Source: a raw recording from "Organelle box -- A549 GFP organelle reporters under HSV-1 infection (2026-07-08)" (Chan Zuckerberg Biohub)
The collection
Live A549 human lung adenocarcinoma cells, each well carrying one GFP organelle marker, were left uninfected or given mCherry-tagged herpes simplex virus 1 (HSV-1) at MOI 3. For this marker there are 21 infected fields (wells B5, C5) and 14 uninfected fields (A5, D5). Fields of one well may overlap and are not independent replicates.

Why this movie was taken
It is one infected field of many, not chosen for what it shows. Top left: GFP-tagged ATP1B3, a plasma membrane marker, as a maximum projection that may not span the cells' whole depth. Top right: label-free phase reconstructed from brightfield. Bottom left: the virus's mCherry, which fills infected cells. Bottom right: Hoechst (DNA). The last three are single planes. Spinning-disk confocal; 0.351 µm per pixel; 7 frames, at 0, 3, 6, 9, 12, 15 and 18 h after virus was added. Cells can move, divide or detach unseen between frames. Fluorescence is shown with gamma 0.7 and fixed contrast; the brightest parts can saturate. Bleaching, drift and focus are uncorrected.

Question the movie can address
Do the ATP1B3 signal, cell shape, nuclei and viral mCherry change over 18 h after virus is added, and if so when and in which cells?

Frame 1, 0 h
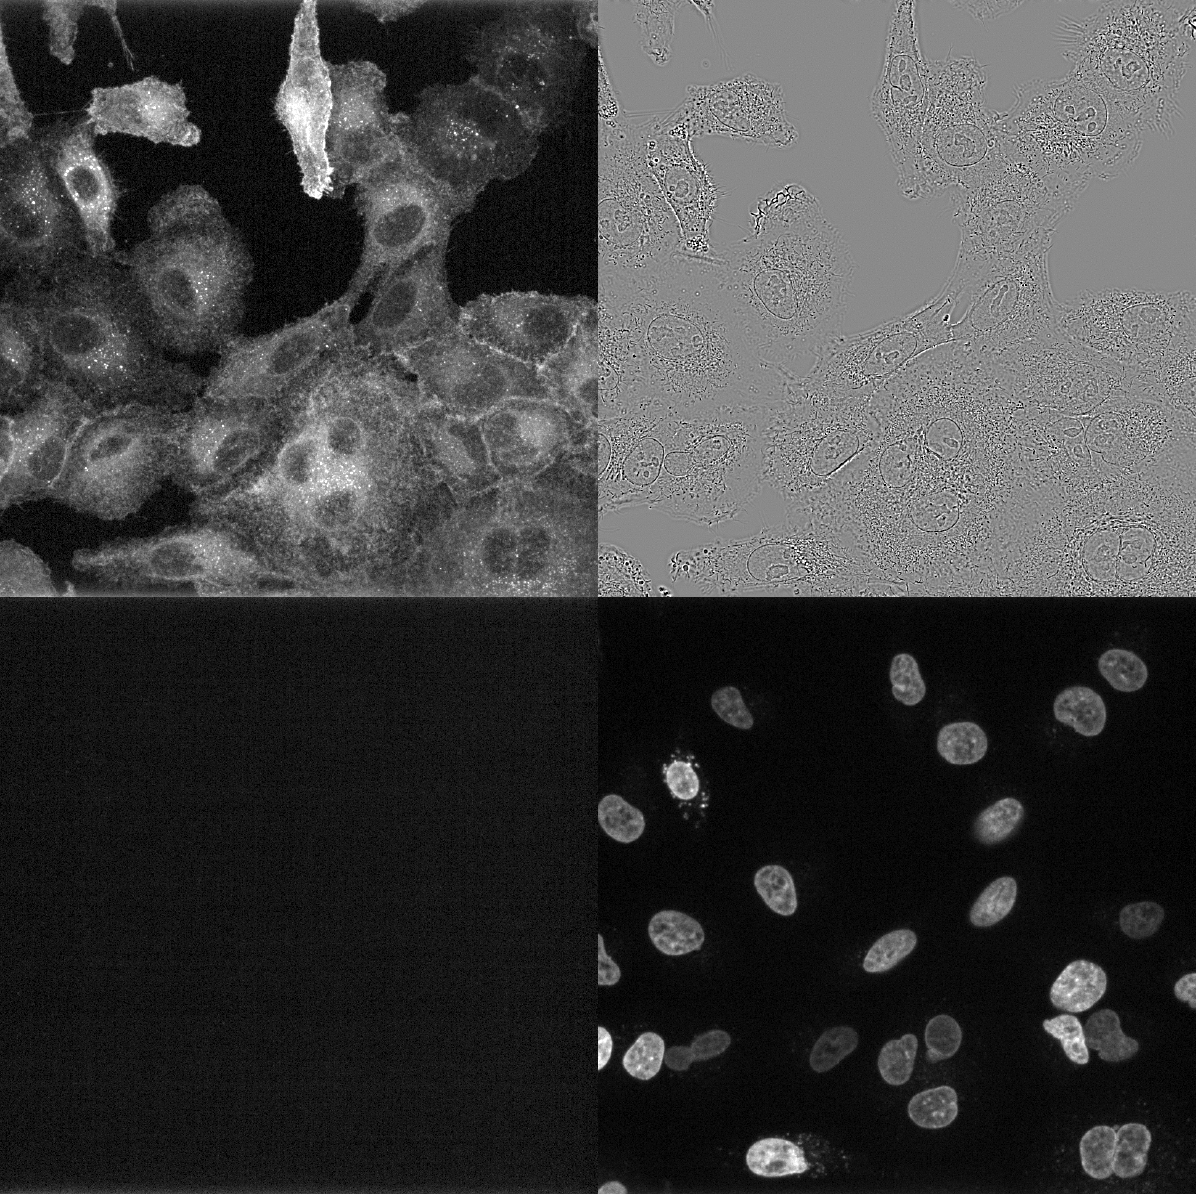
These A549 lung carcinoma cells carry GFP on ATP1B3, a β subunit of the Na⁺/K⁺-ATPase. The β subunit helps the catalytic α subunit fold, leave the ER and reach the plasma membrane, where the pump exports three Na⁺ for two K⁺ and so maintains ion gradients and cell volume. HSV-1 is known to deliver its genome to the nucleus, transcribe and replicate it there, and redirect host gene expression, membranes and cytoskeleton; the movie asks whether and when the pump's distribution, cell shape and nuclei change with that takeover.

At 0 h the cells show no detectable viral expression: mCherry is at background everywhere, as expected before viral genes have had time to act. Most cells are flat and well spread in a patchy, sub-confluent layer. ATP1B3 lines some cell–cell contacts and covers cell surfaces, while perinuclear puncta are probably secretory or endosomal pools. Its level differs between cells; one narrow, elongated cell is especially bright, perhaps partly because it is thicker. Most nuclei are smooth ovals with textured chromatin and visible nucleoli. The baseline is not uniform, though: one large cell appears to hold several nuclei, another holds two pressed together, and two cells, one small and one elongated at the lower edge, have Hoechst-bright nuclei surrounded by cytoplasmic Hoechst specks, so such features cannot later be credited automatically to virus.

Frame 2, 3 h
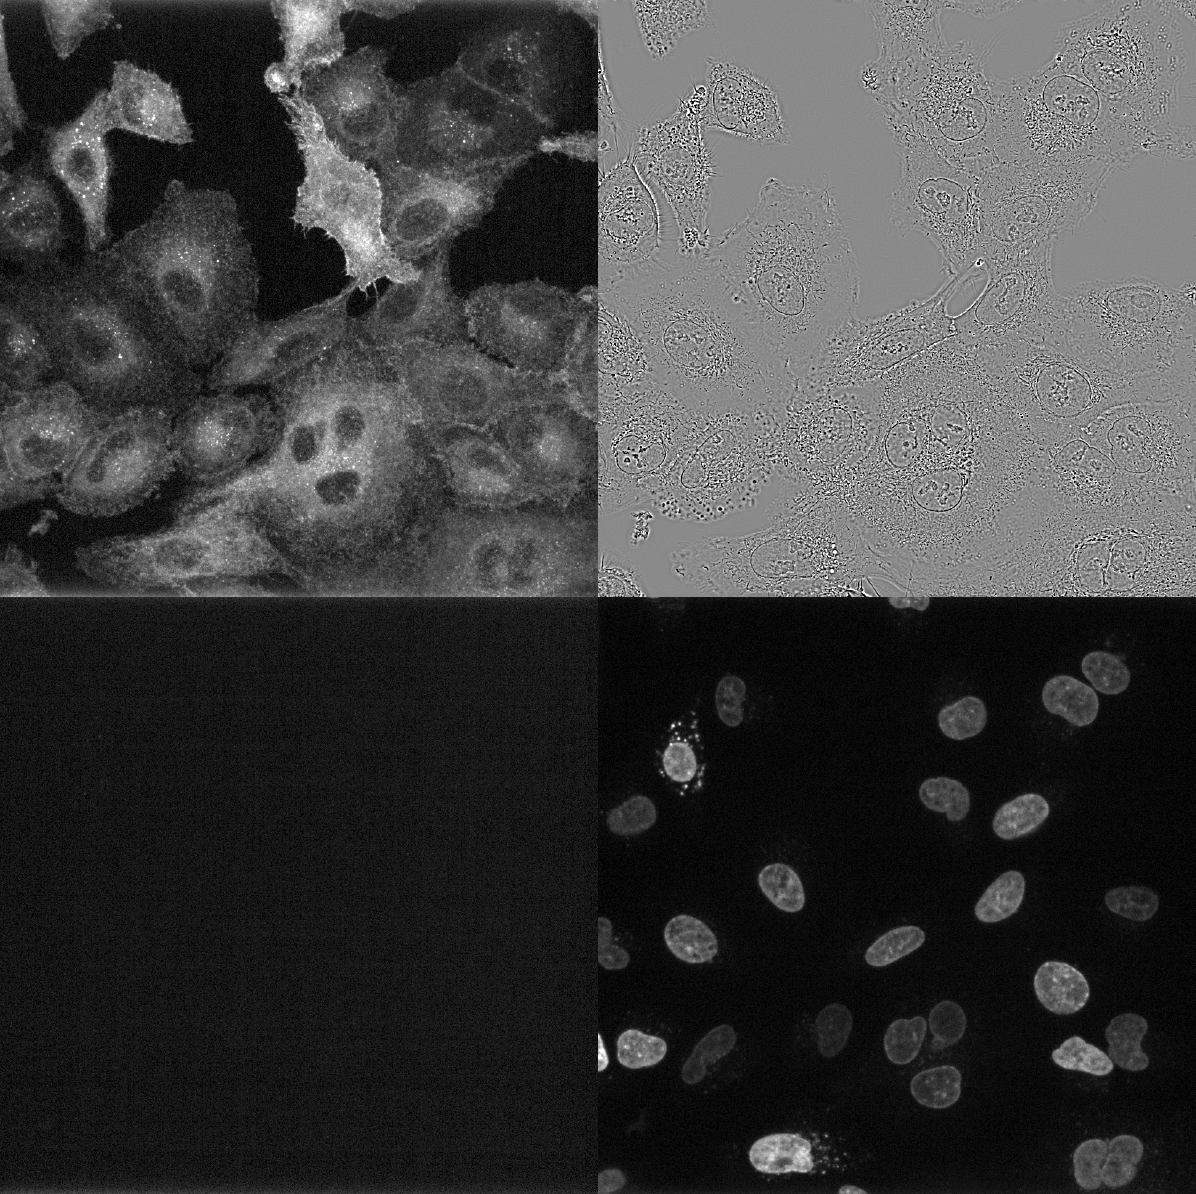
The cells still behave like motile, well-attached A549 cells, with no detectable takeover by the virus. mCherry remains at background, which does not exclude entry: in other work HSV-1 immediate-early and early genes are active by about 3 h, but reporter protein must still accumulate and mature.

The ATP1B3-bright elongated cell has probably migrated into the gap, its nucleus moving some 40 µm; it has broadened and carries thin, spiky membrane protrusions, either filopodia or retraction fibres, on a tail that points back to where it lay. A second ATP1B3-bright cell has entered at the top edge behind it, so the match is likely but not certain. A flat cell beside the gap has widened its leading edge, so actin-driven spreading evidently continues.

ATP1B3 now marks several contacts in the right-hand cluster less sharply, and in the multinucleate cell perinuclear puncta give way to a more diffuse signal with darker nuclear areas. This could reflect remodelled contacts and trafficking, or a shift in the depth projected; one interval cannot assign it to infection. Nuclei remain mostly oval and textured, and both Hoechst-speckled cells persist, with no clear chromatin reorganisation.

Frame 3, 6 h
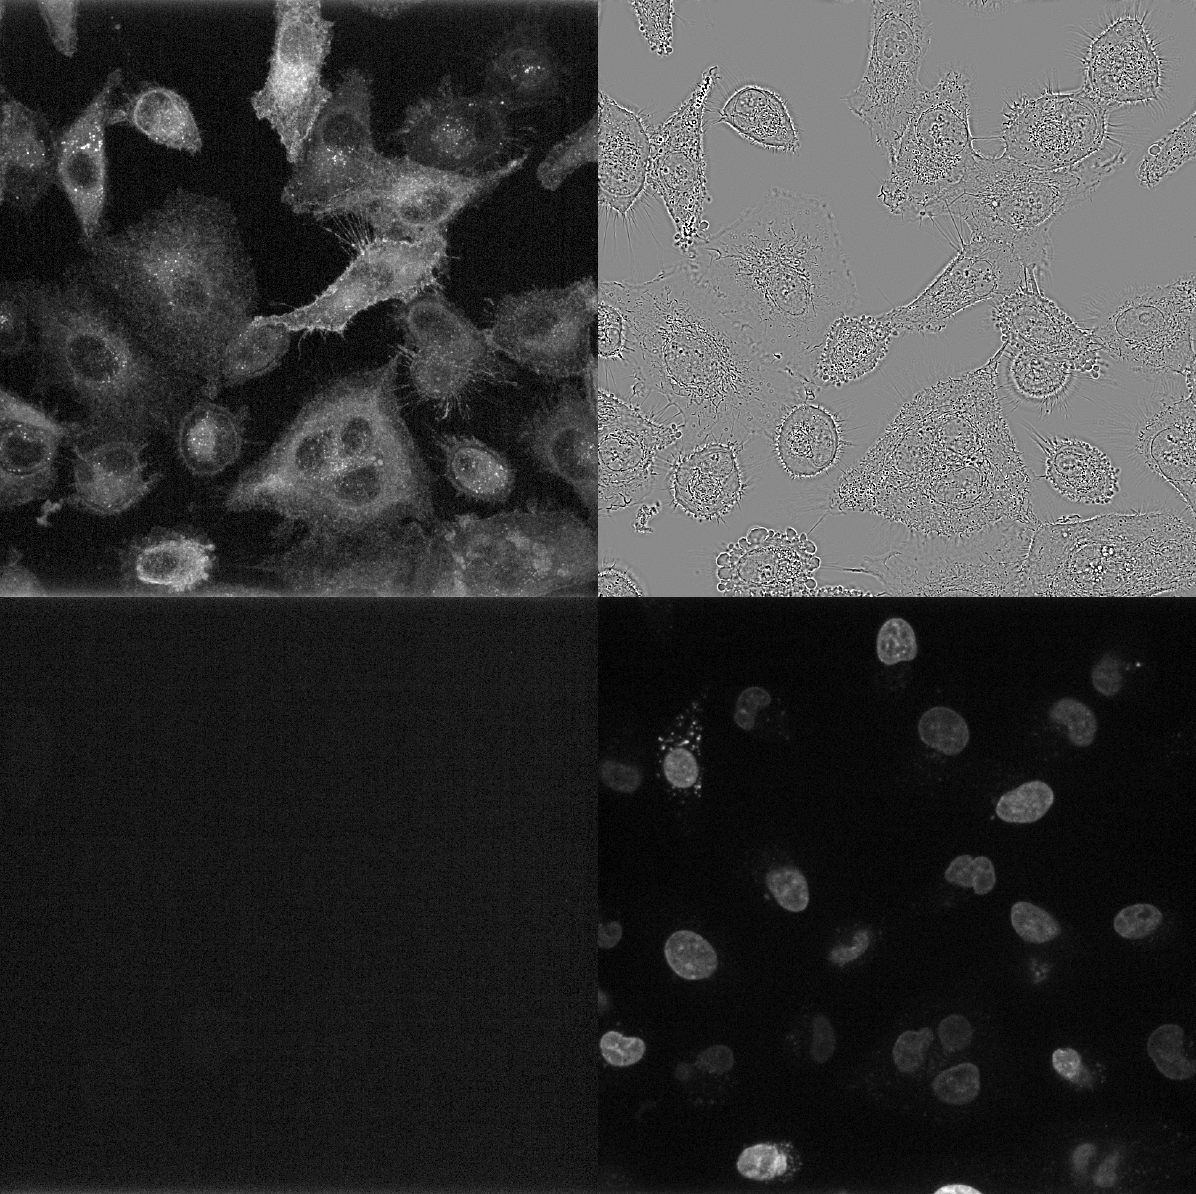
Many cells are now pulling in their edges and losing contact with neighbours, so the nearly continuous lower sheet has broken into separate bodies. Retraction outpaces spreading: ATP1B3-covered area falls from about three-quarters of the field at 0 h to two-thirds, and the multinucleate cell has shrunk to a taut triangle. Several smaller cells are rounding, and ATP1B3-lined fibres radiate from their margins, probably membrane left at persisting adhesions as actomyosin pulls inward. The larger Hoechst-speckled cell at the lower edge has a rim of large blebs, where membrane probably bulges from a weakened cortex.

In other work HSV-1 causes such rounding through early cytoskeletal and adhesion changes. Three contracted cells already carry mCherry barely above background, while most cells show none. Two uninfected fields, one from each control well, gained covered area over these 6 h, so handling or imaging alone is an unlikely cause. The response is uneven: the broad cell beside the gap stays flat.

ATP1B3 remains on surfaces and fibres, but its level within cells is down by more than a third, against about 15% in those uninfected fields. Puncta cluster beside nuclei in some compacted cells. The bright cell moved farther into the gap, and its indented nucleus is now deeply cleft. Several nuclei look dimmer or distorted, but rounding may have shifted them out of the Hoechst plane.

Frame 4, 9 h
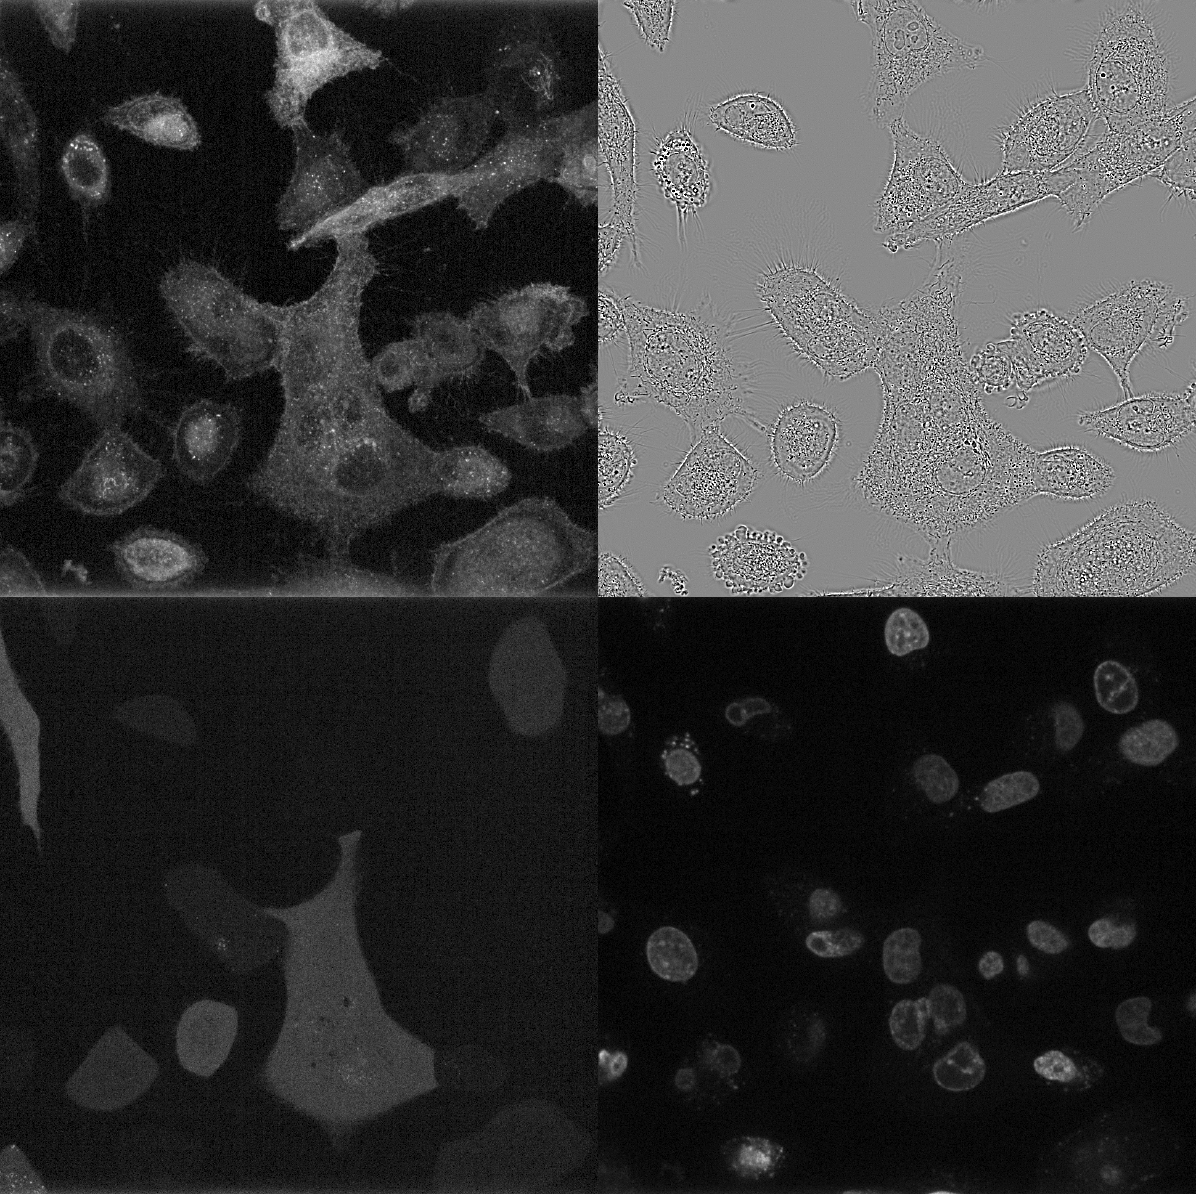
Viral gene expression has become clear in a subset of cells. mCherry now fills the multinucleate cell, an elongated cell at the field's edge and several compact cells, including those at the limit of detection at 6 h, and is fainter in others. This staggered onset probably reflects differences in genome dose, entry time and host state; in other work onset varied by more than 3 h even at MOI 5 (PMC5671993).

Some mCherry-positive nuclei, including one in the multinucleate cell, have hollowed, with DNA at the rim and in a few clumps. In HSV-1 infection, expanding viral replication compartments push host chromatin outward in this way (PMC6832731).

The multinucleate cell now extends into the gap as one continuous mCherry-filled body containing at least four nuclei. The bright gap cell is no longer seen as a separate cell and the fourth nucleus lies close to where it was, so the two may have fused, though overlap or unseen movement could explain this.

The broad cell beside the gap has apparently contracted to an oval with retraction fibres, while its mCherry is still faint. It had one nucleus at 6 h and now shows two, and the small compact cell that touched it is gone as a separate body: a second possible fusion. Blebbing cells lack detectable mCherry, so shape change does not simply follow reporter level. ATP1B3 persists on surfaces and in perinuclear puncta, with no shared redistribution among mCherry-positive cells.

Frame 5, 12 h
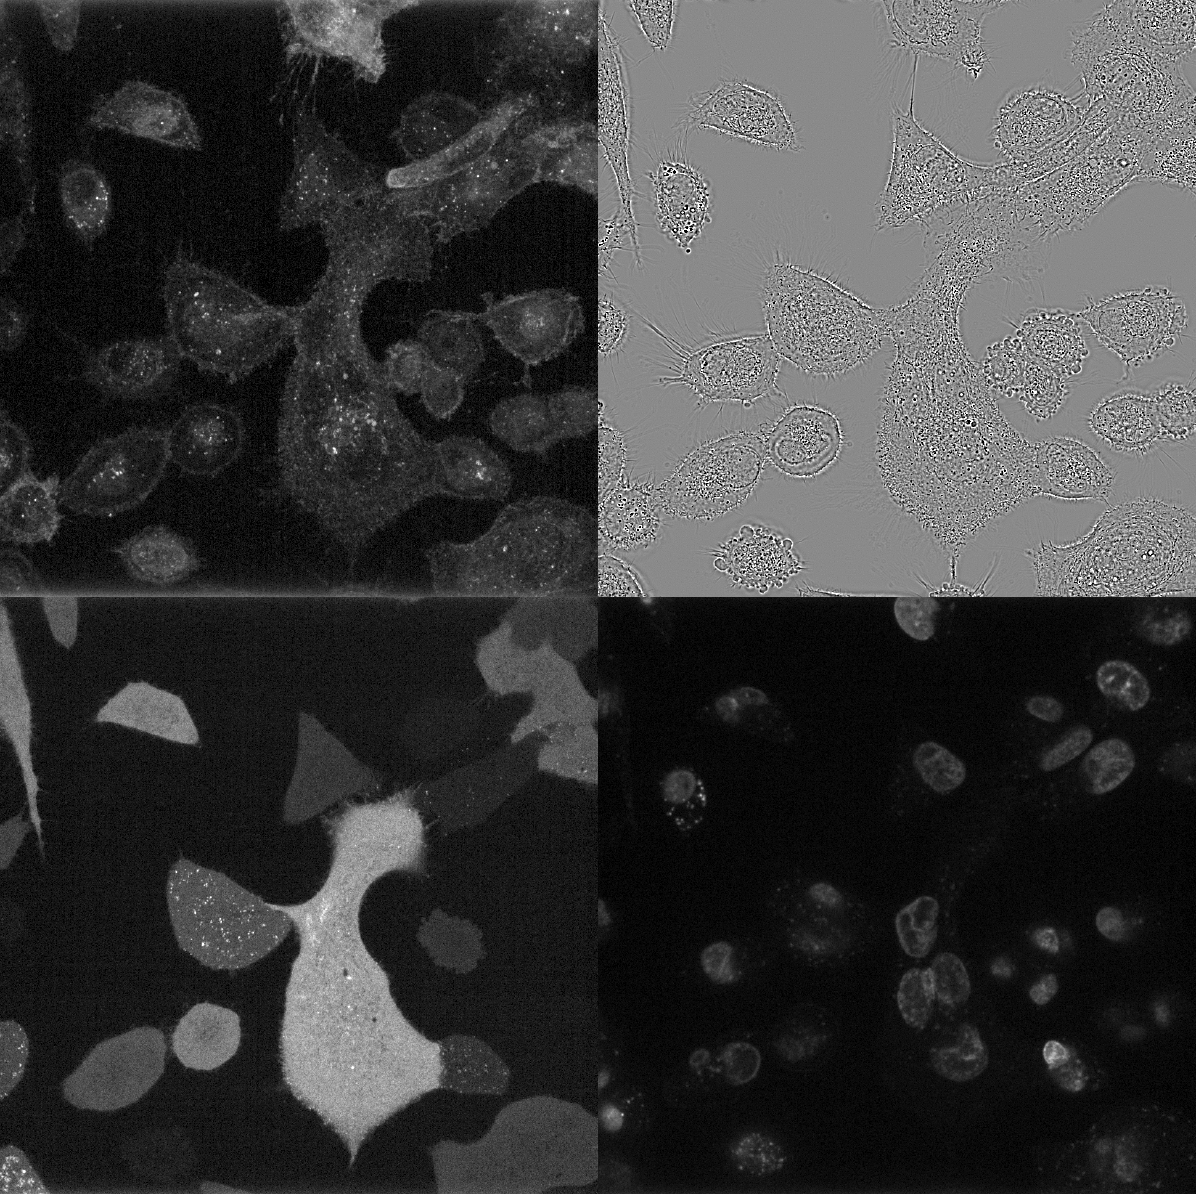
Viral gene expression is now both spreading and intensifying. mCherry rises steeply in the multinucleate cell and the cell near the upper left, and appears in the upper triangular cell and much of the right-hand cluster, consistent with accumulating viral product and late-starting infections. Sharp steps in mCherry between the multinucleate cell and its touching neighbours argue against cytoplasmic continuity with them now; earlier fusion stays unresolved.

One blebbing cell has become faintly mCherry-positive, so rounding can precede detectable reporter. But a flat cell on the left also contracted, leaving retraction fibres, with mCherry still at background. The multinucleate cell instead widened its narrow upper arm into a blunt lobe. Its uppermost nucleus, evenly textured at 9 h, now has dark compartments divided by DNA strands, probably newly expanded viral replication compartments, so nuclei sharing this cytoplasm have reorganised at different times.

ATP1B3 has gathered into brighter puncta beside those nuclei while its surface signal looks weaker, perhaps through endocytosis or stalled secretion. mCherry puncta in two neighbours could be viral assemblies, aggregates or lysosomal mCherry.

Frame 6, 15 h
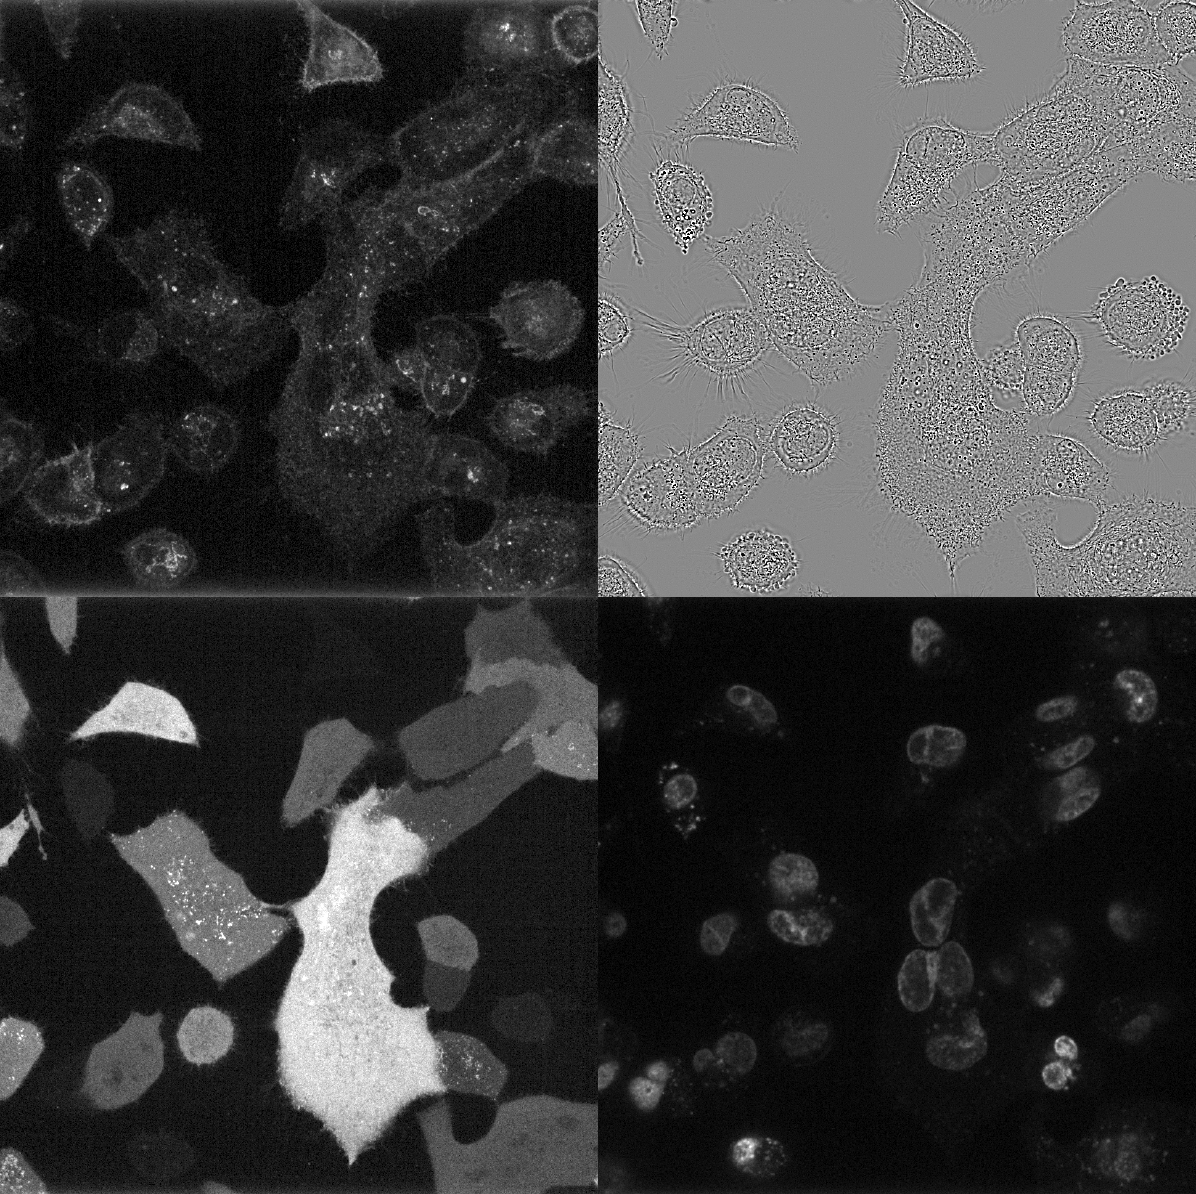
Viral product keeps accumulating, but the infected cells are not simply rounding up. mCherry rises further in the multinucleate cell and the upper-left cell and becomes clear in cells that were faint or negative at 12 h, as expected for staggered infections; the triangular cell at the top edge is just above background.

The punctate neighbour flattens and lengthens despite brighter mCherry, so it still adheres and probably drives actin-based spreading. The two nuclei seen there at 9 h are both clear again, within one evenly mCherry-filled body, which keeps fusion possible, and its mCherry puncta are larger and cluster around them. The central blebbing cluster has resolved largely into a smooth pair with distinct mCherry levels, while the cell to its right blebs more. Earlier contraction and blebbing were therefore partly reversible, not a one-way cytopathic sequence.

The upper triangular cell's nucleus now has rim-like DNA and dark compartments, fitting expanding viral replication zones. Nuclei in the multinucleate cell look plumper and smoother. ATP1B3 within cells is down by about two-thirds since 0 h, against roughly a fifth to a quarter in two uninfected fields, while puncta persist. Bleaching alone therefore cannot explain the loss; reduced host synthesis, internalisation or degradation could, with changed cell thickness contributing.

